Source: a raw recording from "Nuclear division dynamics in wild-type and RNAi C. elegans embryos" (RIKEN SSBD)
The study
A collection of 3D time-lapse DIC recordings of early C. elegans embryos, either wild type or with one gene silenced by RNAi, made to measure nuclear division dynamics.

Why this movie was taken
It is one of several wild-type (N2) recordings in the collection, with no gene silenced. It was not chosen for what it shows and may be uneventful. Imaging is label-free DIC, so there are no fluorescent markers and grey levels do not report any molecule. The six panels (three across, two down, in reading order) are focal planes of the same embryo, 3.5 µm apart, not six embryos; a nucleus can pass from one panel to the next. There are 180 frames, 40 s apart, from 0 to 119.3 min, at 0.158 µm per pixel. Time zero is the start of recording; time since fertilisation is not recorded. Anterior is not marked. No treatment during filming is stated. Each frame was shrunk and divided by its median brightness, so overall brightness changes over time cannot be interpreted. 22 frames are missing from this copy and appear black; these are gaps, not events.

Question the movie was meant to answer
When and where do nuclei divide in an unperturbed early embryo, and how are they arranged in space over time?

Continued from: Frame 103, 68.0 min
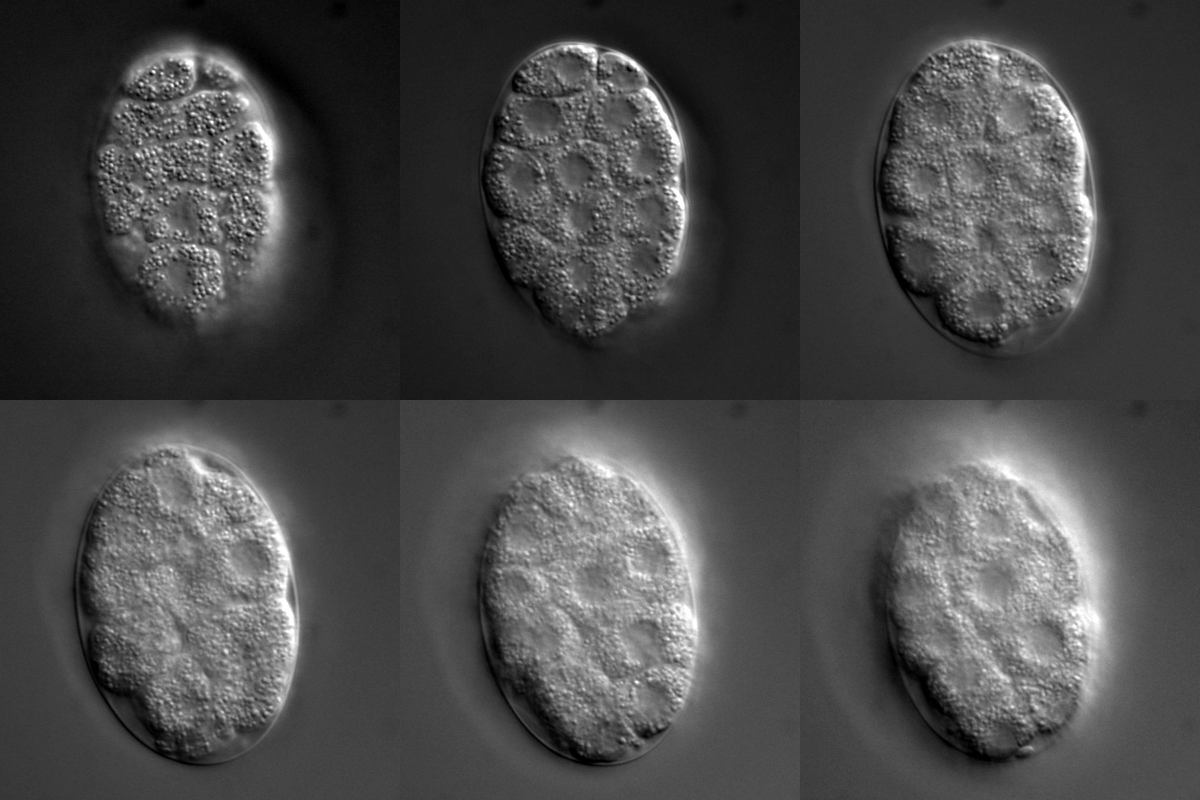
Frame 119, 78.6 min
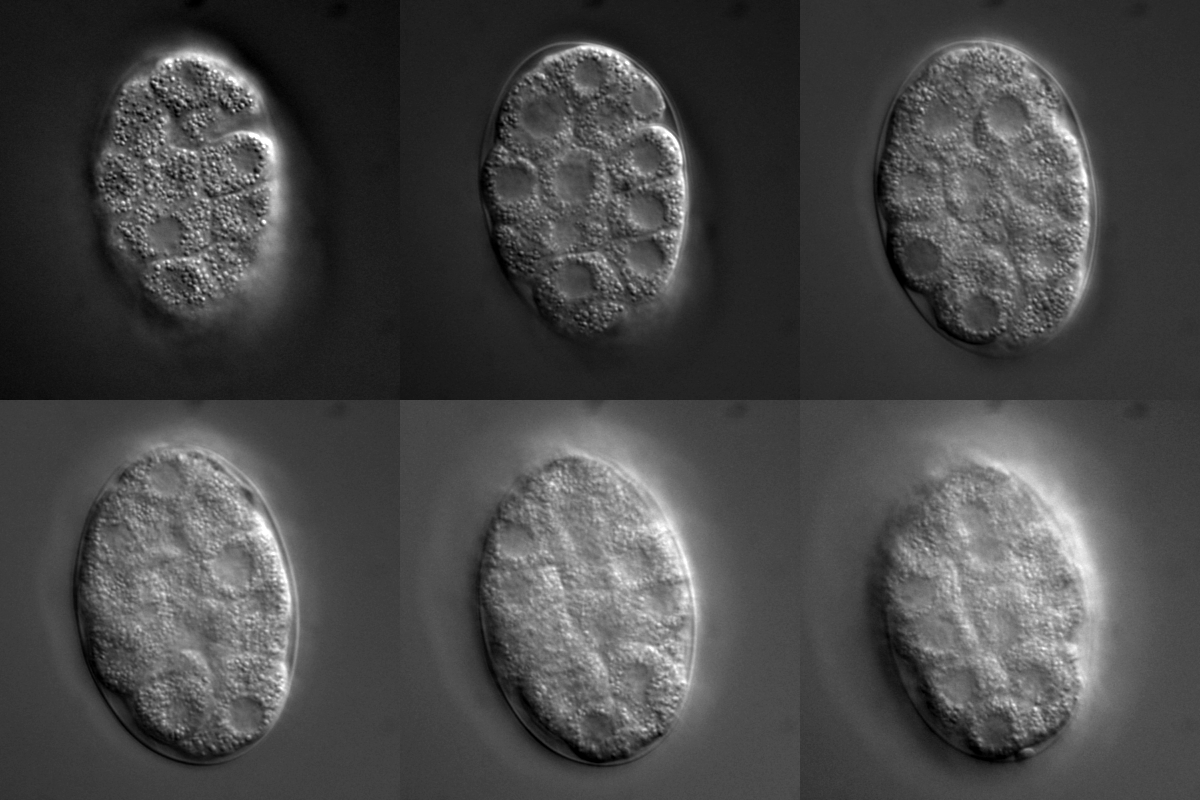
The embryo has reached the stage at which gastrulation begins: MS's daughters divide and an endoderm cell starts to sink. Two deep cells, one central and one on the ventral flank, still had nuclei at 70.0 min. Both had lost them by 73.3 min. By 75.3 min a transverse boundary crossed the central cell's former nuclear region, and a sharp notch had opened on the flank; it had largely smoothed by 78.6 min. They are probably MSp and MSa, about 18–21 min after MS's own breakdown, a longer cycle than AB's 16–17 min, and their division gives about 26 cells.

The probable Ep, traced from E's division, is moving inward. Its nucleus was sharpest in the second plane until 68.7 min and from 70.7 min in the third, 3.5 µm deeper. Above it, between the P4–D pair and a rounded AB cell on the flank, the surface sank into a pit with a small granular patch at its floor. In other work, Ea and Ep internalise from the 26-cell stage using apical myosin while neighbours extend over them (PMC3583717); myosin is not visible here. Ea still lies on the ventral flank.

Most AB nuclei enlarged and sharpened, presumably by nuclear import. The probable Ca nucleus has become broad and oblong, perhaps approaching mitosis. P4 and D keep nuclei.

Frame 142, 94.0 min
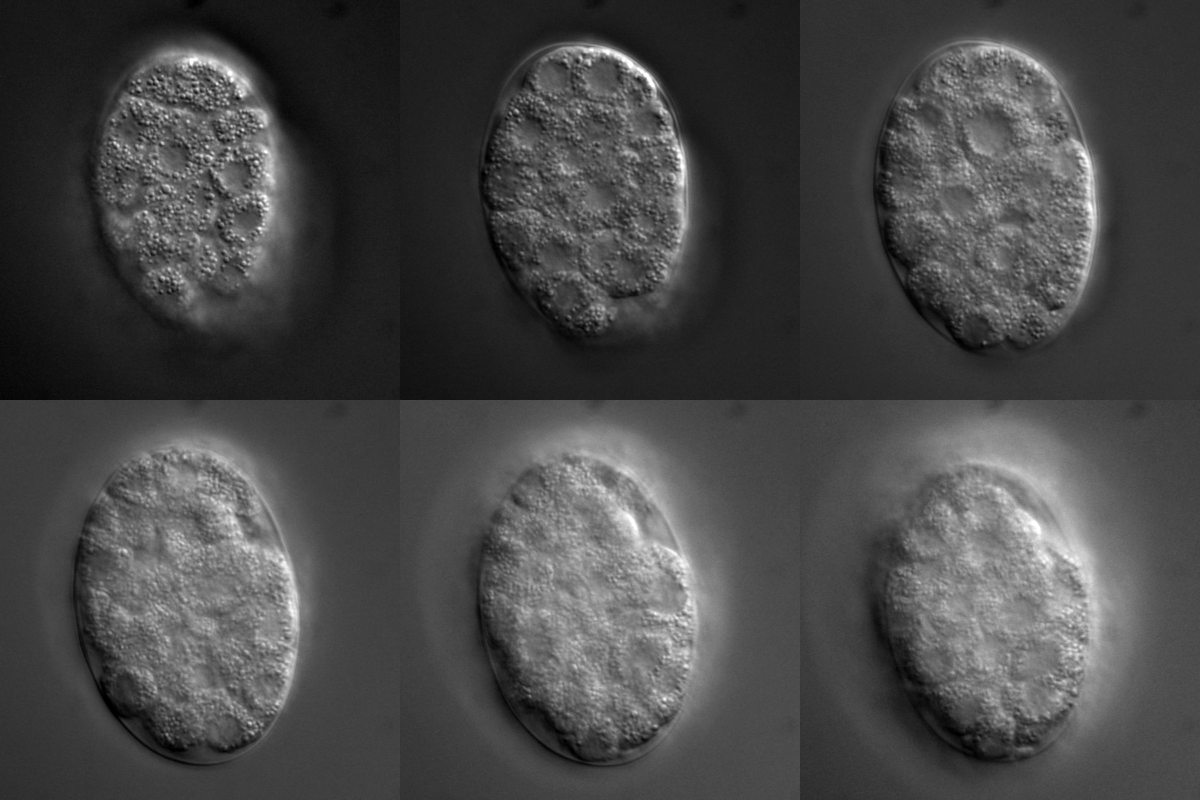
Both endoderm cells have become internal, while the C and then the AB cells divide. The pit above Ep narrowed and was covered by neighbours by about 83–85 min. Ea's nucleus moved from about 8 to 12.5 µm from the ventral margin between 80.0 and 94.0 min, and by 91–92 min a neighbour's nucleus lay between it and the surface, while an AB nucleus on the same flank stayed 6–8 µm from its margin to 88 min. This is gastrulation, probably driven by apical myosin and covering neighbours. Both nuclei stayed crisp while other lineages divided, fitting the long Ea/Ep cycle known from other work (PMC4152275); Ea's outline fades at 94.0 min.

Ca lost its oblong nucleus by 81.3 min and a boundary crossed that region by 84.0 min, a cycle of roughly 23–25 min; the dorsal posterior cell, probably Cp, split at about the same time. Many AB nuclei remained distinct at 86.6 min. Cells near the anterior pole then rounded out strongly, and between 88.6 and 94.0 min larger discs gave way to smaller nuclei in smaller cells. AB cycles have thus lengthened from 16–17 to roughly 24–28 min, perhaps as replication slows or mitotic regulators are depleted. The total is probably above 40 cells.

In the deep planes, the ventral-posterior flank has withdrawn from the eggshell since about 84 min, probably as these cells moved in, although mitotic rounding could add to it.

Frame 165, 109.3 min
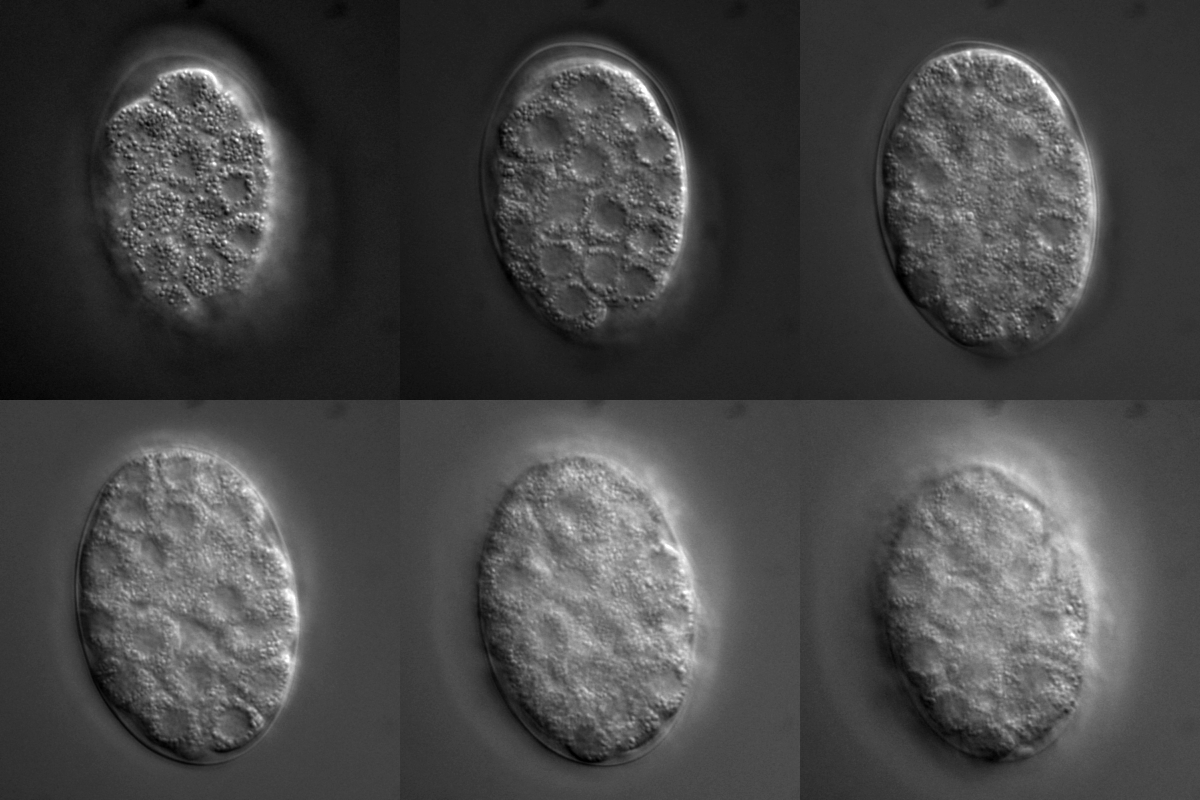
The internal endoderm cells have entered mitosis while the surface cells enter a longer interphase, in which they repack more than they divide. Ea's nucleus faded at about 94–96 min. Ep's stayed crisp until 96.7 min and was lost between 97.3 and 98.6 min. These breakdowns come about 40–44 min after E's, roughly twice the cycle of MS's daughters. In other work, raised WEE-1.1 lengthens the Ea and Ep cycles to 40–42 min, and the cells ingress first (PMC4152275); here too they divide only after moving inside. Their daughters and furrows cannot be followed among the deep cells.

Most superficial nuclei are distinct by 99.3 min and broad and sharp by 109.3 min, consistent with continued nuclear import, and I see no synchronous AB round. The roughly 15 min without one supports the lengthened cycle.

In the deep planes, a flank cell bulged beside the withdrawn surface at 96.6 min; cells then refilled the gap, mostly by 104.0 min. Meanwhile, upper cells at the same end became lobed and withdrew from the shell. Perivitelline fluid has thus probably been redistributed as the tissue shifted, perhaps through further gastrulation movements, mitotic rounding or slight rolling. No further ingressing cell is resolved.

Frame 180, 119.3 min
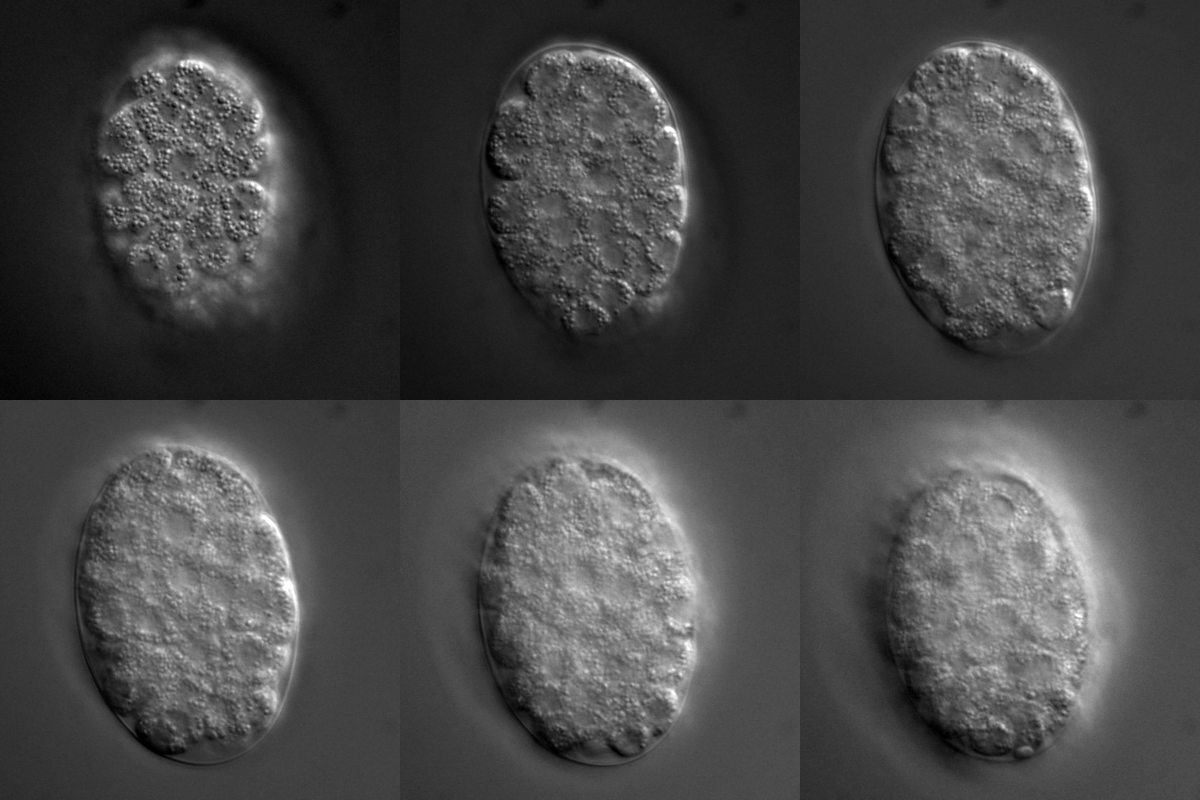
The superficial cells have left their long interphase for another cleavage round, probably AB's 32-to-64-cell division, about 24–25 min after the last. At 109.3 min the upper planes still held broad, sharp nuclei. By 112.6 min a flank cell had rounded up and protruded toward the shell, as in actomyosin-driven mitotic rounding, and by 114.6–116.0 min grooves isolated many rounded lobes. Nuclei faded at different times: some opposite-flank nuclei stayed crisp until about 114.6–116.0 min, and several deep discs remain at 119.3 min. The round is therefore staggered, as AB sublineages drift apart and slower lineages keep their own clocks.

By 119.3 min the upper surface is scalloped into smaller cells with few clear nuclei, consistent with recent or ongoing cytokinesis, although individual sister pairs cannot be traced. The cells have also refilled the gap at the withdrawn end. Rounding probably redistributed the perivitelline fluid; gastrulation may contribute, but no ingressing cell is resolved.

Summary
This wild-type egg becomes a gastrulating embryo through polarised, lineage-timed cleavage. Pronuclei met off-centre, centred by 1.3 min and lost their envelopes at 2–4 min; P0 then cleaved unequally into AB and P1 (6–8.7 min). In other work, PAR polarity and cortical dynein displace the spindle and give AB faster mitotic entry. Here AB furrowed at 20.0 min, about 2 min before P1, and its skew produced the four-cell rhomboid.

Later AB rounds cleaved at about 33–36, 48–50.7, 65–66 and 88.6–94 min, with a staggered round under way at 112–119 min. The P1 descendants followed in a fixed order: EMS by 37.3 min and P2 at 40–41.3 min; then MS (53–55), E (55–56), C (59–60) and P3 (65–66 min), giving about 24 cells. MS's daughters divided at 73–76 min and C's at 81–84 min. From about 70 min the E daughters Ep and then Ea moved inside, and only at 94–99 min did they enter mitosis. Nuclei repeatedly broke down, re-formed and enlarged inside a fixed shell, as cells became smaller without growth.

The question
Largely answered to about 24 cells. Times and places are clear for P0 centrally (2–8.7 min), AB before P1 (16–24.7 min), then ABa and ABp together with EMS and P2 later (30.7–41 min), and for the next divisions of MS, E, C and P3. Nuclei first lie along the long axis, then form a rhomboid, then spread through depth as ABa and ABp divide. P3, C and the E daughters lie at the posterior, with MS deeper on the ventral flank. The synchronous AB rounds at 46–51 and 62–68 min are also evident. After about 68 min, the MS, C and E daughters can still be followed, but AB appears mainly as waves. Most AB sister pairs, the E daughters' furrows and the later fates of P4 and D remain uncertain, owing to dense packing, coarse planes and missing frames.

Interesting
First, the two endoderm cells sank in while their neighbours divided. Ep's nucleus went one plane (3.5 µm) deeper at about 70 min, beneath a pit that closed by about 85 min, and Ea's went from 6 to 12.5 µm from the ventral margin between 62.7 and 94 min, with a neighbour moving over it. Both waited about 40–44 min between mitoses, matching the long cycle that WEE-1.1 imposes in other work (PMC4152275). The inward movement and delay are fairly certain; whether the delay is needed for ingression is not. Image membrane, myosin and histone markers, with and without wee-1.1.

Second, AB cycles stayed near 14–17 min for several rounds, then lengthened to roughly 24–28 min after 66 min, while synchrony loosened. Slower replication or depleted mitotic regulators could explain this. I am fairly confident of the slowing, not its cause; track histone and PCNA reporters in many temperature-controlled embryos, altering CDC-25 or PLK-1 dose.

Third, AB's skew rose sharply within 40–80 s (18.7–20.0 min), starting before a furrow was visible. Chiral cortical flow sets this skew in other work (PMC7394549), while spindle elongation against the shell could add to it. The timing is clear, the mechanism not reported here; image tubulin and myosin, altering RhoA activity or severing the spindle.

